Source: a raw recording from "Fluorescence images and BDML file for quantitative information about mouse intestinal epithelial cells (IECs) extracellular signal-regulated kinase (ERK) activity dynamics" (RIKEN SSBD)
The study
ERK activity was imaged in mouse small-intestinal epithelium, in a living mouse and in organoids, with the nuclear FRET sensor EKAREV-NLS, before and after drugs or growth factor. Only part of the study is available.

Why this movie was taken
It is the in vivo run named as following intravenous TPA (a phorbol ester, 0.1 mg/kg) in an anaesthetised mouse; the exact injection time is unknown and there is no baseline in this file. Two-photon imaging (840 nm), at crypt level (inferred from appearance). Left, grey: sensor brightness (CFP+FRET), showing nuclei. Right: FRET/CFP ratio, blue (1.15, lower ERK activity) through cyan, green and yellow to red (1.78, higher), dimmed by brightness; the range is specific to this movie. Top: maximum projection of 9 planes 4 µm apart, ratio from the brightest plane. Bottom: plane 3 alone. 20 frames, 90 s apart, 0 to 28.5 min; 0.828 µm/pixel. Drift is not corrected and tissue moves; bands in the first frame are an artefact. Channel order is inferred. Colour outside nuclei does not report ERK.

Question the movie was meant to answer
Does the ERK sensor ratio in the nuclei change over the half hour recorded after TPA, and if so when, in which direction and in which cells?

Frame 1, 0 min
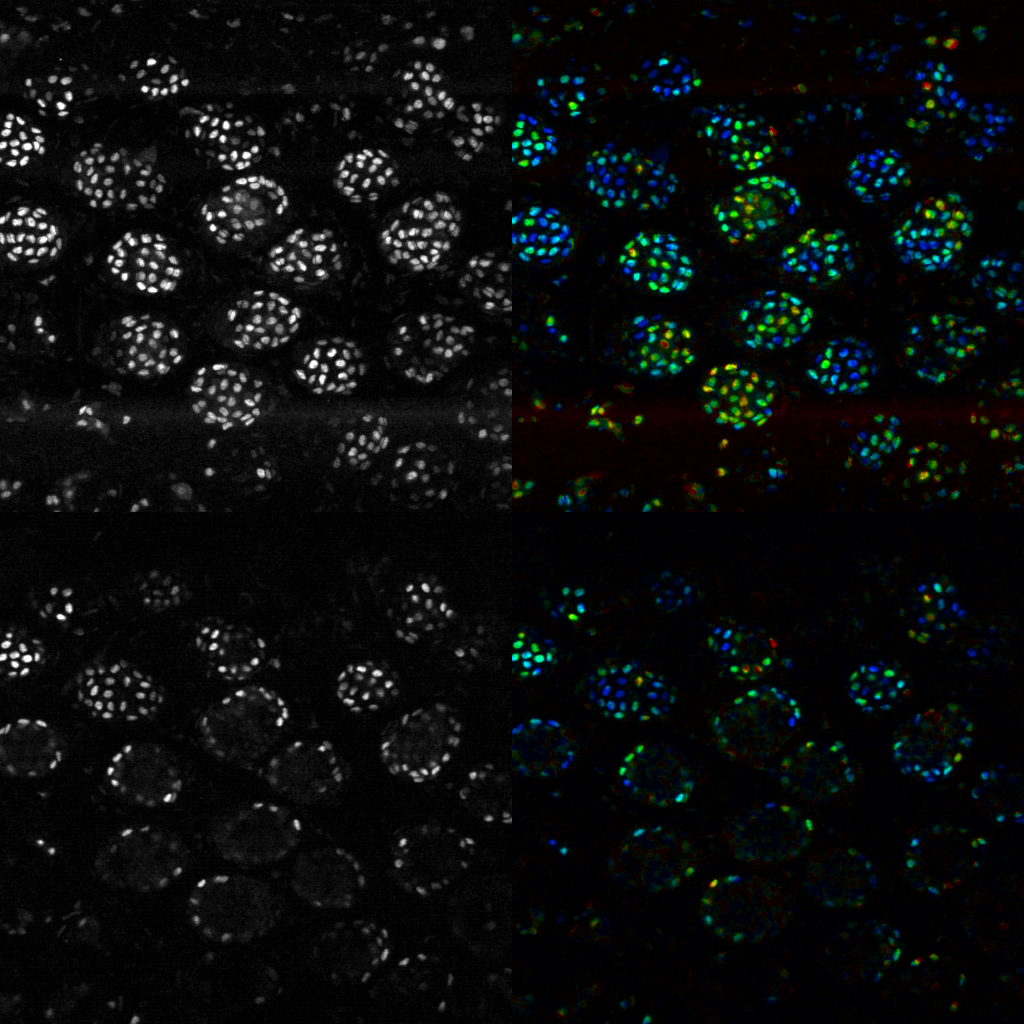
The system is the mouse small-intestinal epithelium at what appears to be crypt level. Each cluster of nuclei is one crypt, and the single plane cuts several of them into rings: a one-cell-thick epithelium with nuclei near its outer, basal side, around dim apical cytoplasm and lumen. Sparse nuclei between crypts probably belong to lamina propria cells.

Crypt cells divide and renew the lining, and from other work, EGF-family receptors drive Ras, Raf, MEK and then ERK to support this. In EKAREV-NLS, phosphorylation by ERK folds the sensor and raises FRET, while phosphatases reverse it, so the nuclear ratio reports their balance. TPA mimics diacylglycerol and activates protein kinase C, which can feed into Ras and Raf without growth factor. The test is whether that input, delivered through the blood, shifts ERK activity, and in which cells.

At this first time point ERK activity is mostly low to intermediate and mosaic. Some crypts are almost uniformly low, one near the lower centre is clearly higher, and neighbouring nuclei within a crypt often differ. This may reflect cell-to-cell signalling differences, though depth and dim signal could contribute. Because the injection time is unknown, this is a starting point, not a proven untreated baseline.

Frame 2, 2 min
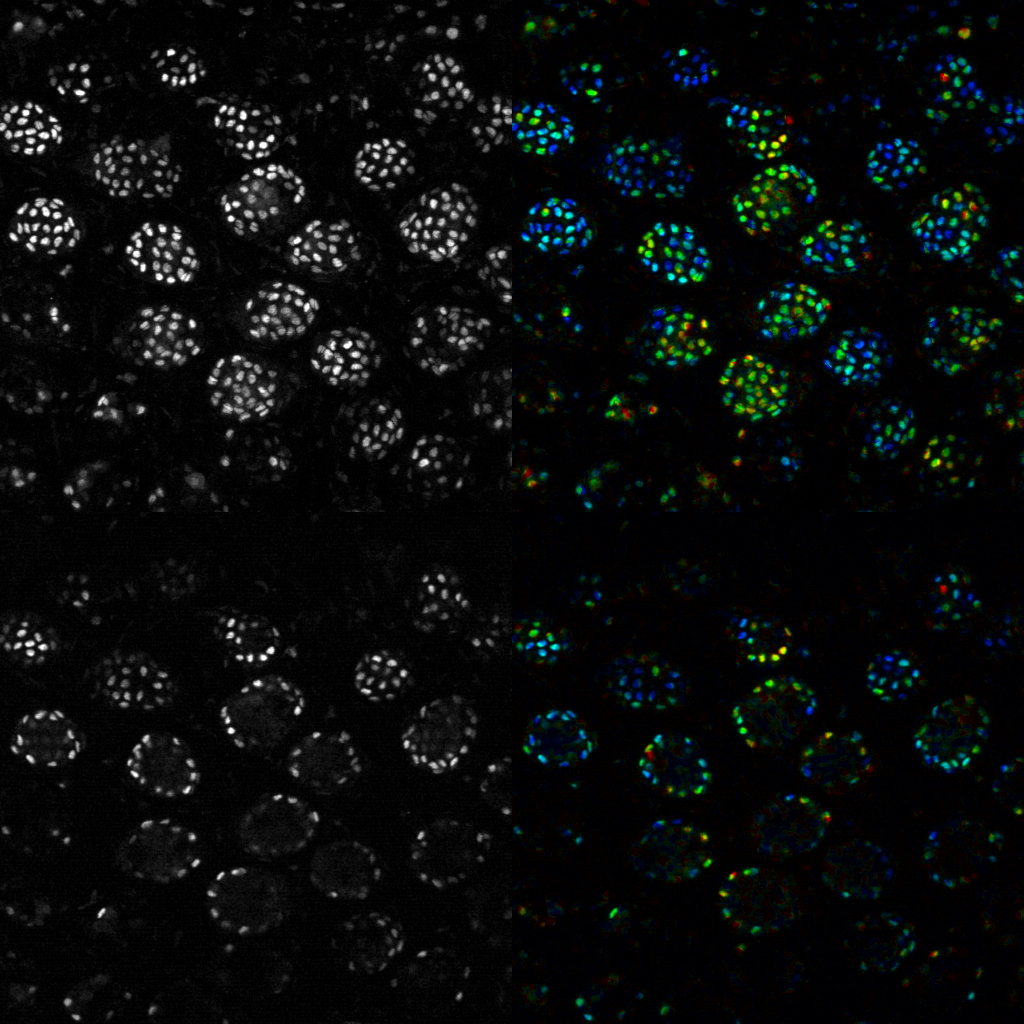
ERK activity has not made a clear tissue-wide move in these first 90 seconds. The crypts keep their ranking: the lower-central crypt is still among the highest, while the one just beside it and several toward the upper part of the field stay low. That persistence strengthens the earlier reading that at least the crypt-to-crypt differences are real signalling states rather than momentary noise, though a fixed difference in depth could also persist.

A few nuclei along one side of an upper-central crypt read higher than before, and some low crypts look slightly raised. These shifts are small, and the whole mucosa has slid by roughly 15–20 µm, probably through gut motility or breathing, so slightly different depths may be sampled. If TPA has already reached the crypts, protein kinase C has not yet produced a uniform rise; it may equally not have arrived, or ERK may already have responded before recording began.

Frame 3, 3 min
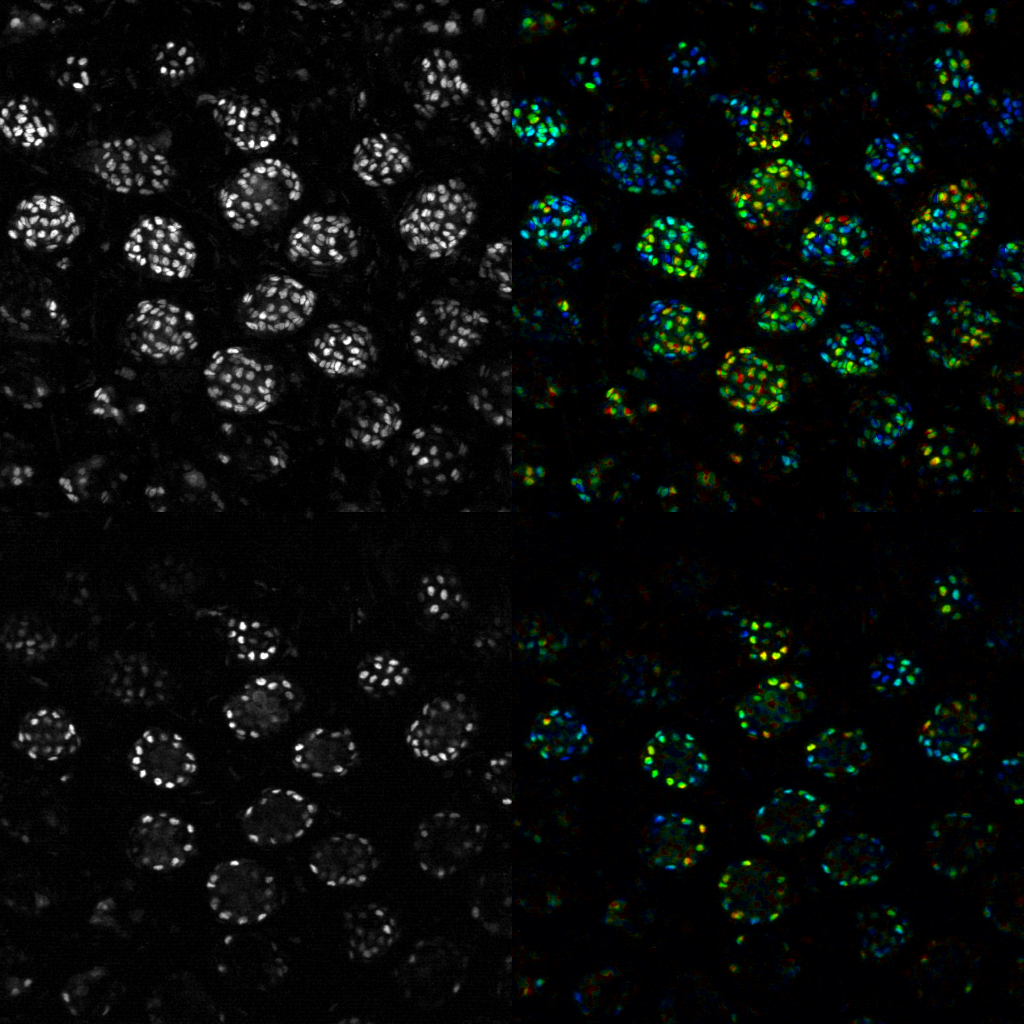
ERK activity has begun to rise, and almost the whole crypt epithelium takes part. Nearly every crypt reads higher than in the first two time points, and the average nuclear ratio goes from about 1.33 to 1.39, the first step clearly larger than the change at 2 min. The left-central crypt moves from low to intermediate, and the high lower-central crypt and the one near the right edge hold more upper-range nuclei. The single plane rises too, so this is not just a product of the projection.

The rise is uneven. The lowest crypts, including the broad upper-left, small upper-right and small top ones, have barely moved, so crypts briefly differ more than before. A rise within minutes fits protein kinase C feeding into Raf and MEK, since it needs no new protein synthesis; unequal TPA delivery or phosphatase activity could probably stagger it. The mucosa also shifted in depth, but such a shift should not lift nearly every crypt while preserving their ranking.

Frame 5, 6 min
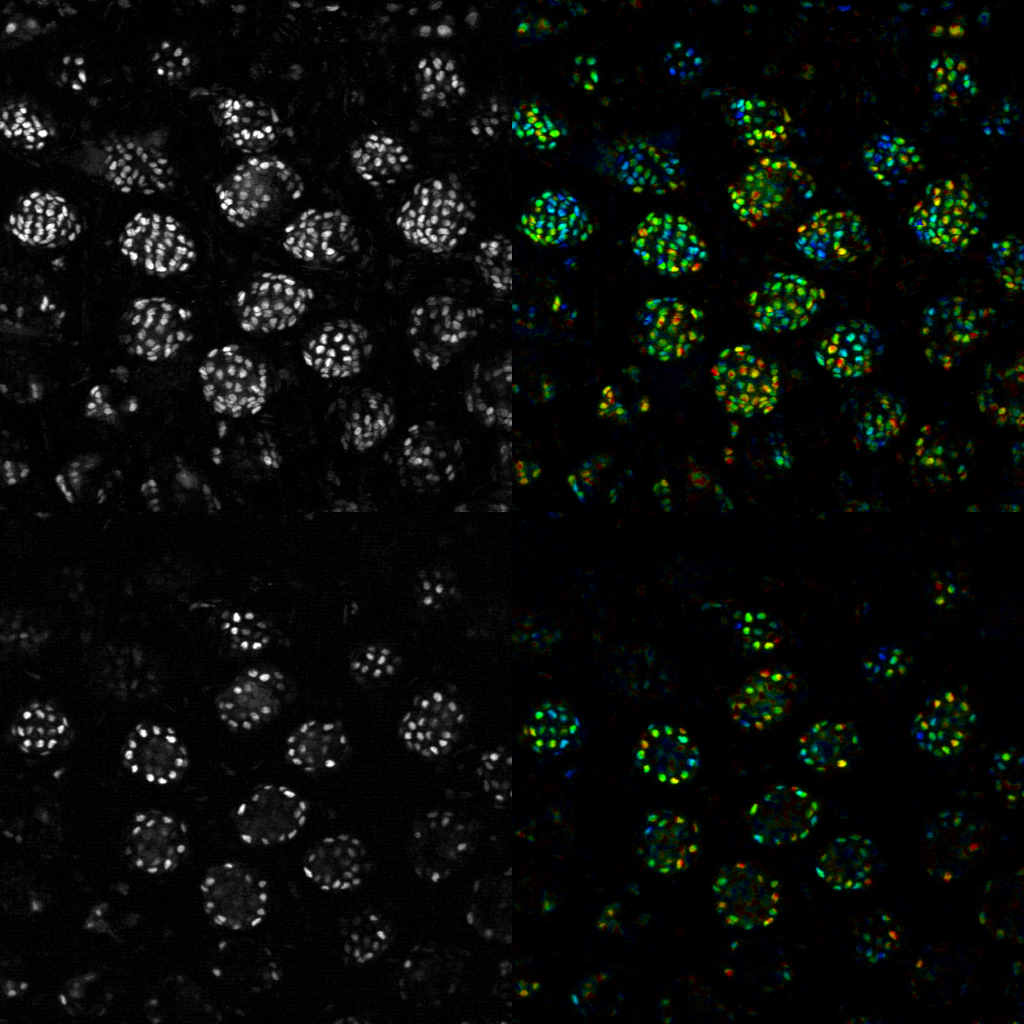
ERK activity has risen across the crypt epithelium, so the increase at 3 min was the start of a shared response rather than isolated fluctuation. Most of the further gain came by about 4.5 min, and the step since then is small. Crypts that were mostly low have joined in: the far-left crypt and its broad neighbour above gain intermediate nuclei. The central crypt moves further into the intermediate range, and the already high lower-central crypt gains a little. The far-left and central crypts also rise in the single plane, despite continuing tissue movement.

The response is unequal. In the small upper-right crypt, most nuclei climb to intermediate while a small group on one side stays very low. This fits a common input, probably TPA-activated protein kinase C driving Raf–MEK–ERK, added to different starting states and limited by each cell's phosphatases. Release of EGF-receptor ligands could contribute: in mouse skin, the ERK bursts TPA promotes need EGF receptors and their ligands [PMC4337632]. The ratio cannot separate these routes, and without a baseline TPA's role remains inferred.

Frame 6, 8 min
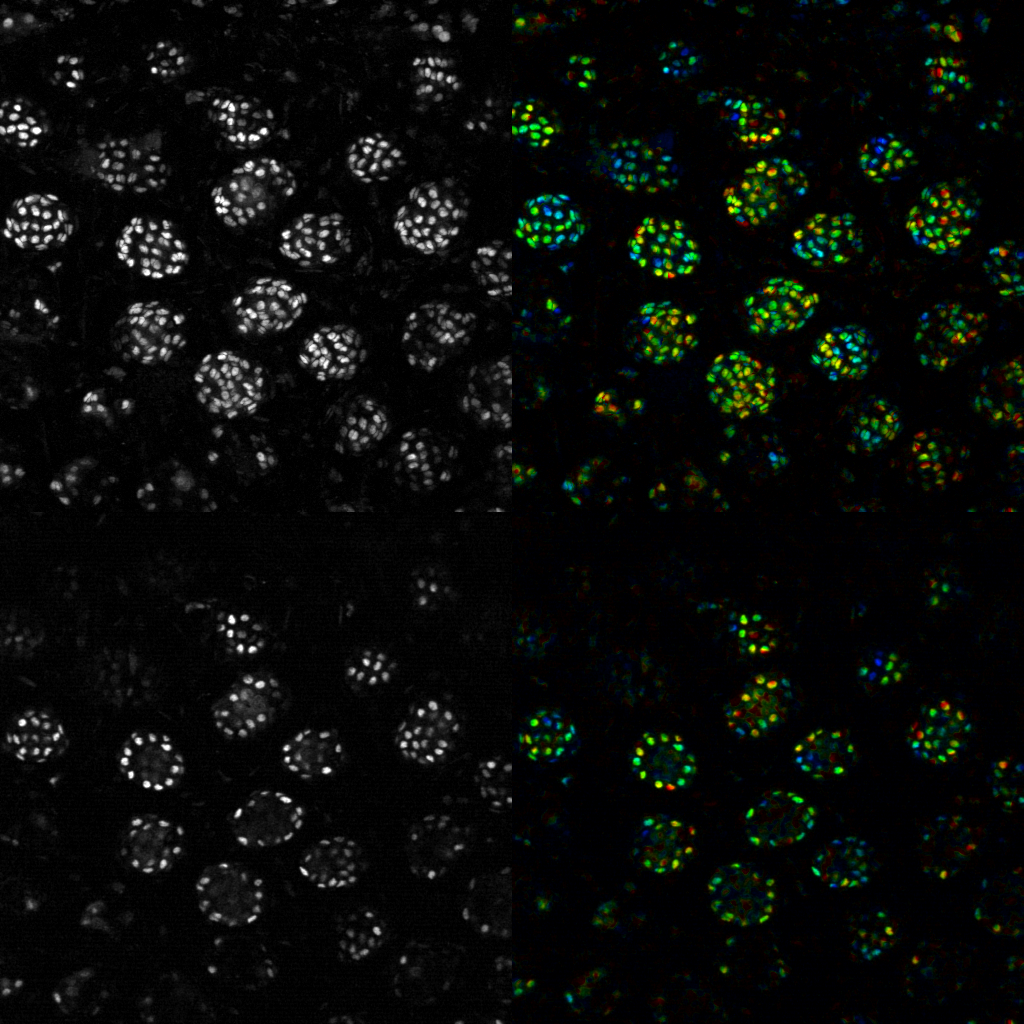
ERK activity has nearly levelled off: the average nuclear ratio is about 1.46, up only slightly from 6 min, and the large upward steps seen between 2 and 4.5 min have ended. Strongly low nuclei, about a third of those in crypts at the start, are now fewer than one in ten. The far-left crypt loses a few low nuclei and the small upper-right crypt gains intermediate ones, mainly among its already responding cells. The high lower-central crypt has stayed level since about 4.5 min.

Levelling could mean that ERK's negative feedback onto Raf and upstream activators, together with phosphatases, is beginning to balance the PKC-driven input; the sensor or pathway nearing a ceiling in the highest cells could look similar. That is a guess, because the ratio shows only the outcome. Low nuclei still sit beside higher ones, and the broad upper-left crypt remains comparatively low, so the response is unequal between cells and between crypts.

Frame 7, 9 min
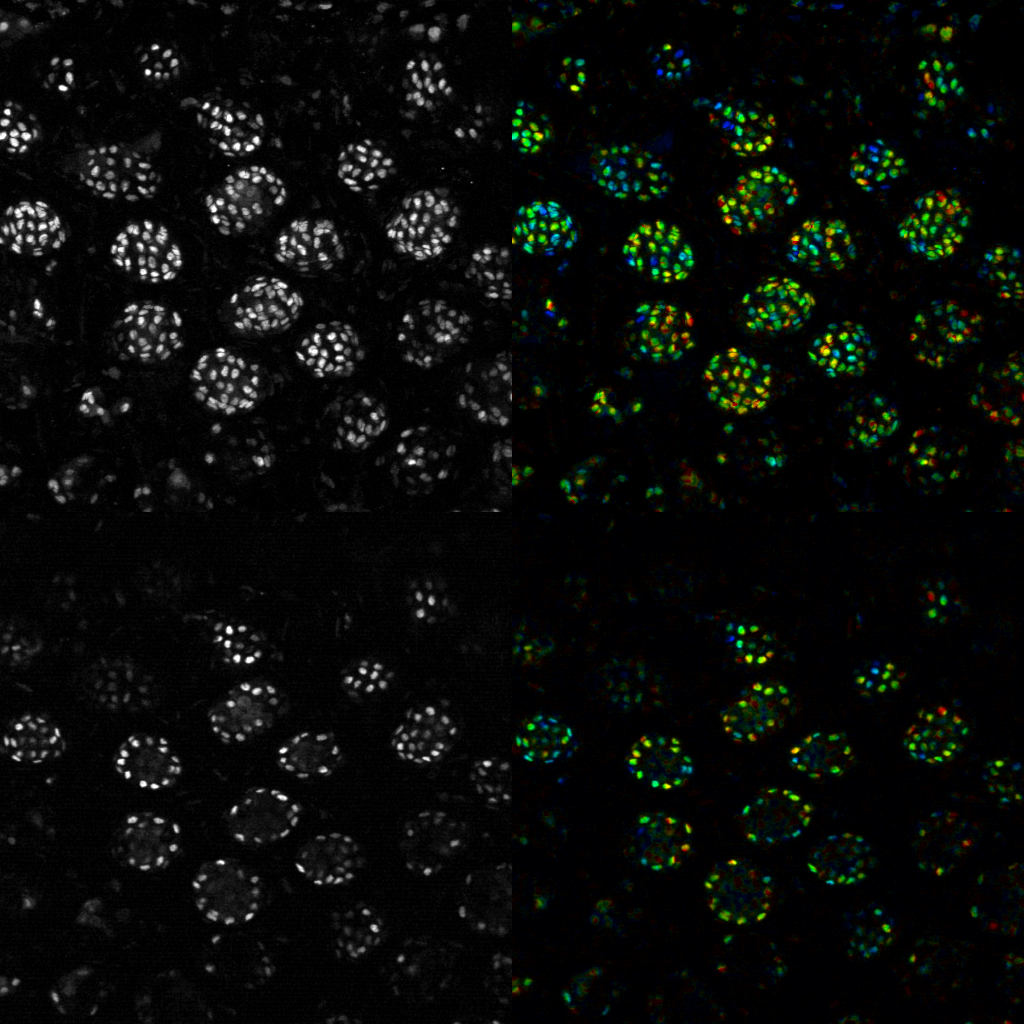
ERK activity holds its raised, uneven level, with no further shared gain. The high lower-central crypt shows more upper-range nuclei, also in its single-plane ring, and the central crypt gains a few in the projection but not in the ring. Both changes are about as large as frame-to-frame scatter, so neither shows a new rise, and neither crypt shows a fall that would reveal strong feedback.

The low crypts have not caught up. The broad upper-left and small top crypts keep many low nuclei and the far-left stays low-to-intermediate. In the small upper-right crypt, most cells now read intermediate, yet a few neighbours remain near the bottom of the range, as they were at the start. Since neighbours in one crypt probably receive similar TPA, such contrasts suggest that cells differ in receptor input, PKC coupling or phosphatase activity. Tissue sliding could account for some single-nucleus differences, but not easily for a low group in the same place each time.

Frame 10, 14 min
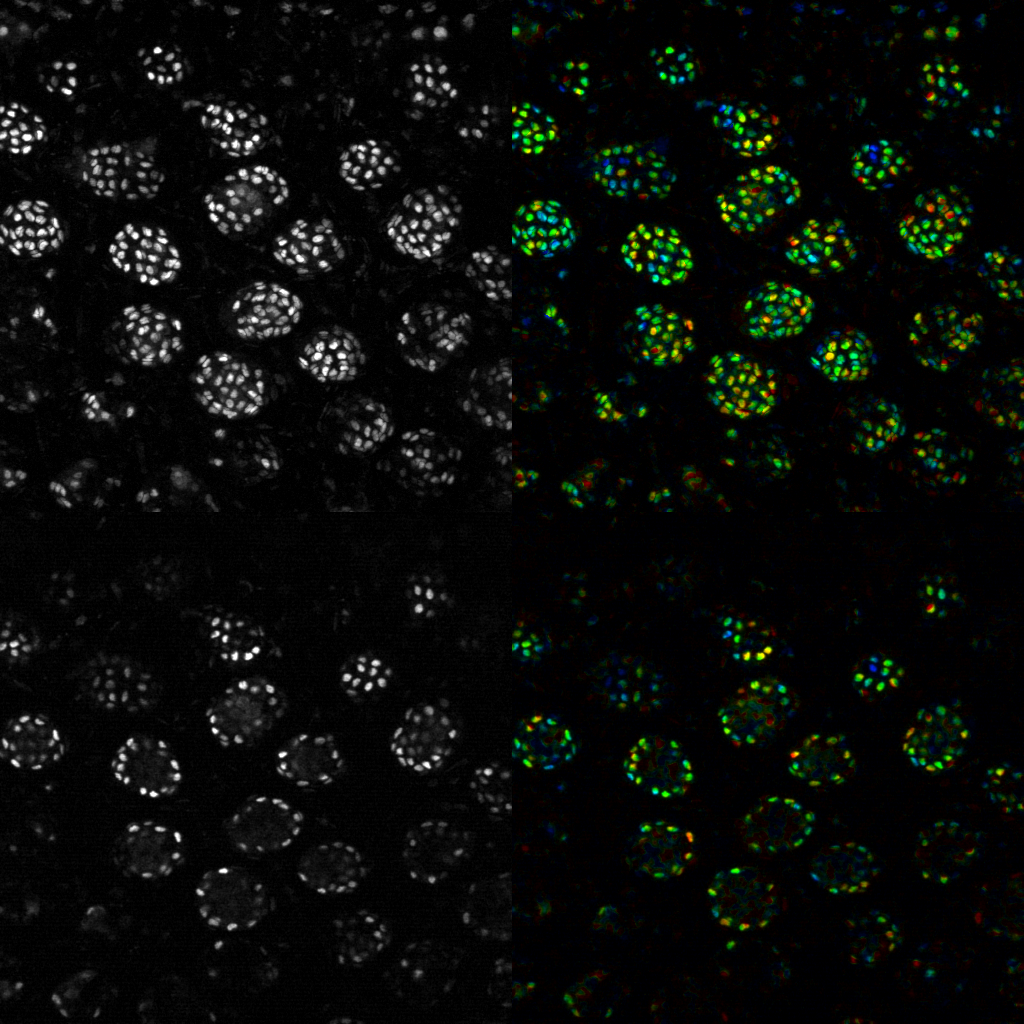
ERK activity sits on a raised plateau that has changed little on average since about 8 min, while crypts that lagged continue to gain. The small crypt near the top loses most of its very low nuclei, the broad upper-left crypt loses some of its low ones, and the crypt just right of centre gains intermediate nuclei. The far-left crypt, which made most of its move by about 4.5 min, only creeps upward. The high lower-central and central crypts do not climb further, so differences between crypts narrow.

A plateau fits continuing PKC input balanced by phosphatases and ERK feedback, but the ratio cannot identify which of these sets the level. TPA is metabolised slowly compared with diacylglycerol, so it could probably sustain this input. Low nuclei persist along one side of the small upper-right crypt, also in its single plane. On the low side of the crypt below the left-central one, by contrast, some nuclei now read nearer intermediate, so low cells do not all behave alike.

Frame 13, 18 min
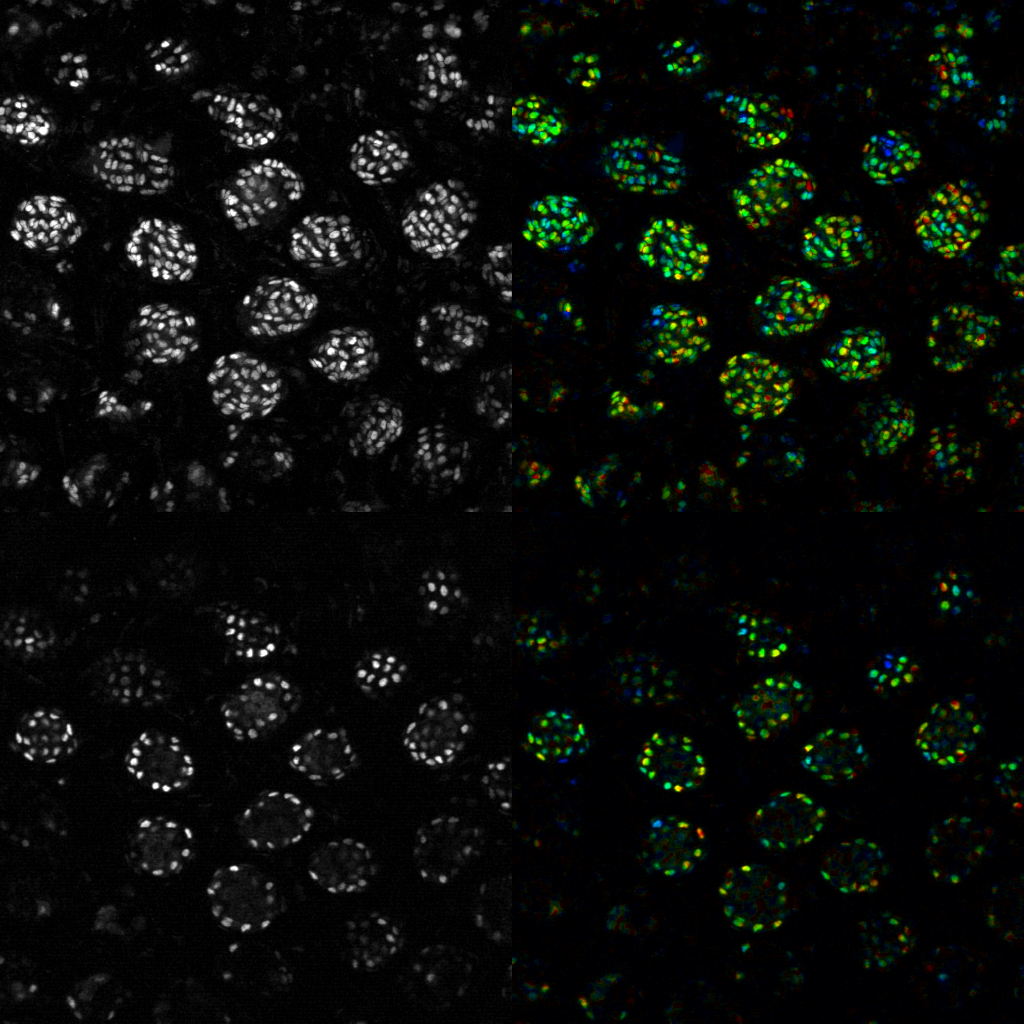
ERK activity holds its raised, uneven plateau, with one modest further gain in the slowest crypt. The broad upper-left crypt has been losing low nuclei little by little since about 4.5 min and continues to do so through 18 min, so it responds slowly rather than failing to respond. Its nuclei are dim in the single plane, which makes the exact size of the gain uncertain. The high lower-central crypt stays high without climbing, and the far-left crypt changes no more than ordinary scatter.

The small upper-right crypt keeps its group of low nuclei beside intermediate neighbours across successive time points, strengthening the case for stable differences between cells, perhaps in cell type, PKC isoforms or phosphatases. On the low side of the crypt below the left-central one, some nuclei read low again. Activity has not fallen back overall, so any negative feedback has not visibly ended the response. Doubled nuclei at 18 min show motion during the stack, so many single-nucleus changes remain uncertain.

